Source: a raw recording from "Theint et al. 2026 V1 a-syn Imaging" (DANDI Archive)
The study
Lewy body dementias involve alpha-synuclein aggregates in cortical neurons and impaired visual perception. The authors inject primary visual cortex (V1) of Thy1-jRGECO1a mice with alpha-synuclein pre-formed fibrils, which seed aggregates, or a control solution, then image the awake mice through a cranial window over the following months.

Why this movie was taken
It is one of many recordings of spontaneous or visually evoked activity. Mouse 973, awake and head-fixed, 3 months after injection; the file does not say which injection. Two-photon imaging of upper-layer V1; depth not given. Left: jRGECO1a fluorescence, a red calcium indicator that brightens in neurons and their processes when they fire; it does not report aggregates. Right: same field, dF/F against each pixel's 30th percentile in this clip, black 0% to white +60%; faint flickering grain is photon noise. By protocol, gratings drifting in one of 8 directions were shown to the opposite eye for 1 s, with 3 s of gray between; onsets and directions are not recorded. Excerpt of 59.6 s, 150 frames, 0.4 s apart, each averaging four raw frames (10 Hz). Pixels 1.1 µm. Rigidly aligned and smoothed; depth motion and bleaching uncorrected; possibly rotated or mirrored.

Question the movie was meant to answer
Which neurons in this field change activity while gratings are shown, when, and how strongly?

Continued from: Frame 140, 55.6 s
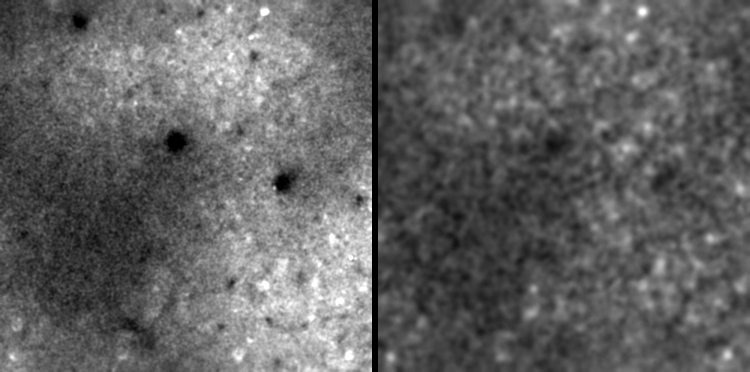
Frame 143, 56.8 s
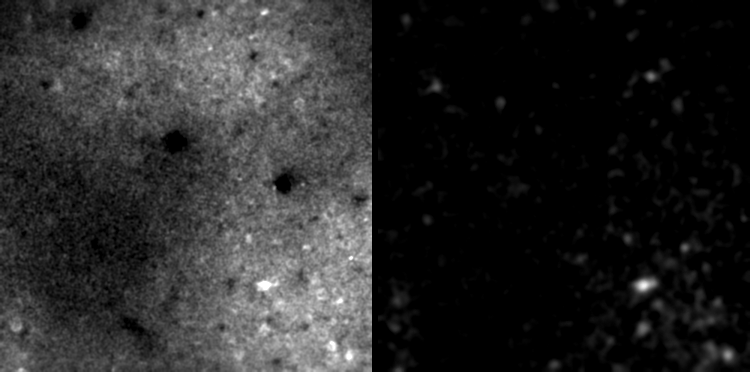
The shared volley reaches its height, then stops, while one lower-right neuron keeps firing through its end. Neuropil is 22% above baseline at 56.0 s, the highest value so far, still 14% at 56.4 s and 3% below baseline at 56.8 s. The lower-right neuron rises little more than its surroundings at 55.6-56.0 s, then stands at about 50% at 56.4 s and 40% at 56.8 s as they fall, so it fires mainly as the volley ends. The signal extends to one side because an adjacent soma, raised by about 33% at 56.8 s, is probably active too.

Many cells lead with the volley at 56.0 s: an upper pair left of centre and a source bordering the dim region at almost 60%, and at the same level a lower-right soma that has risen with most earlier volleys. The pair is down to about 24% at 56.4 s and gone by 56.8 s, while the lower-right soma fades from 44% to 14%, as calcium clearance would allow. Upper-right cells appear at 56.4 s and leave only weak remnants.

The collapse at 56.8 s follows the volley as earlier troughs did, so it most likely marks the end of the grating-driven input.

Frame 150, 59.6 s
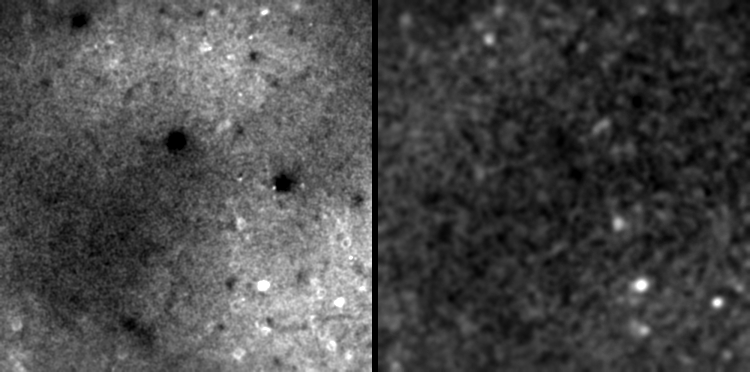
The lower-right neuron fires in what looks like two separate bouts. Its calcium signal reaches the +60% ceiling at 57.2 s and stays strong through 58.0 s, even as neuropil dips at 57.6 s. It is down to about 27% at 58.4 s although the background is slightly up, so calcium was clearing, then returns to the ceiling at 58.8 s with little neuropil change, which favours renewed spiking. It is still strong at 59.6 s. The bouts begin about 2.4 s apart (56.4 and 58.8 s) and neither starts when a grating response is expected to begin, so this cell is probably firing spontaneously or with behaviour, not following each grating.

A neuron above the right vessel stays raised from 57.6 to 58.8 s and has faded by 59.2 s against similar neuropil, again suggesting clearance. A soma nearer the right edge, the one that has risen with most volleys, builds from about 20% at 58.4 s to nearly 60% at 59.6 s.

Neuropil is up again by about 12% at 59.6 s, 4 s after the 55.6 s rise, and fainter newcomers come with it. The clip thus shows sparse firing of two kinds: cells that rise with a shared response repeating at the grating cycle, and cells that burst independently of it.

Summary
In this V1 field, spikes in pyramidal neurons let calcium in and jRGECO1a reports it; the indicator's fast decay (half-decay 0.11-0.18 s in V1 of anaesthetised mice of these lines, PMC6181368) lets a soma brighten and fade within a frame or two. Two kinds of activity overlap. Neuropil across the patch rises together about every 4 s, the stimulus cycle: averaged over 15 cycles it is 5-6% above baseline at 3.6-4.4 s of each cycle and 4-5% below in the next 0.8 s, with peaks of 21-22% at 32.0 and 56.0 s. The rhythm accounts for roughly 30% of the field-wide variance; the rest, such as the low spell at 42.0-42.8 s and the rise at 50.4 s, is off-cycle.

Some somata fire with these volleys: the top-edge neuron (0.0, 20.0, 32.0, 39.6, 52.0 s), a lower-left corner neuron (12.0, 16.4, 44.0 s) and two toward the lower right edge. Others burst on their own: the neuron right of the central vessel (38.8, 53.2 s), one above the central field (47.2-48.8 s) and a lower-right neuron (29.6-32.0, 39.6, 52.0, 56.4-59.6 s), which only sometimes coincides with a volley. Most labelled somata stay near baseline in any one frame.

The troughs are probably not loss of focus: vessels keep their size and stationary bright specks keep their contrast through them. Small movements cannot be excluded.

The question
The movie answers more of this than it first seems. Grating times are not recorded, but the shared 4 s rhythm reveals them indirectly: gratings probably start near 3.5 s and every 4 s after, if the rise is an onset response rather than an offset response. The rhythm is significant here and in other grating recordings (a second one from this mouse and three other mice), but absent in this mouse's black-screen recording. By the same kind of test, 64 of 237 active sources vary with the cycle here, against 2 of 267 in the black-screen recording; some of the 64 may only fail to follow the neuropil. Strong cycle-linked cells reach 40-60% dF/F or more, where the display saturates, so true peaks are unknown. Directions are not given, so tuning cannot be measured, and single responses can still coincide with spontaneous firing. Nothing here bears on alpha-synuclein.

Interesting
Patterns return after 32 s. The set of active cells at one volley resembles that eight cycles later (mean correlation 0.18, against 0.02 or less at other intervals; shuffled trials reach this in fewer than 1 in 1000). Pairs include 12.0 and 44.0 s, and 7.6 and 39.6 s. Eight directions shown in a fixed order would do this. A second recording of this mouse and one other mouse show it; two other mice do not clearly. Confidence is moderate; the stimulus log would settle it.

Stable bright puncta. Tiny specks, several beside the right vessel, keep their contrast while the surroundings swing by about 16-18%, so they do not report calcium. In these mice jRGECO1a accumulates in lysosomes (PMC6181368); lipofuscin or perivascular cells are alternatives. Lysosomal (LAMP1) and perivascular-cell staining, plus unlabelled littermates, would separate these.

A trough after each volley. Neuropil usually falls below its mid-cycle level within about a second of the rise. Inhibition or synaptic depression after the response, or absorption by increased blood volume, could cause it; this movie cannot choose. Confidence is high in the average trough, low in its cause. A calcium-independent fluorophore in the same neurons would reveal absorption or movement, and running and pupil video would show how much off-cycle change follows behaviour.

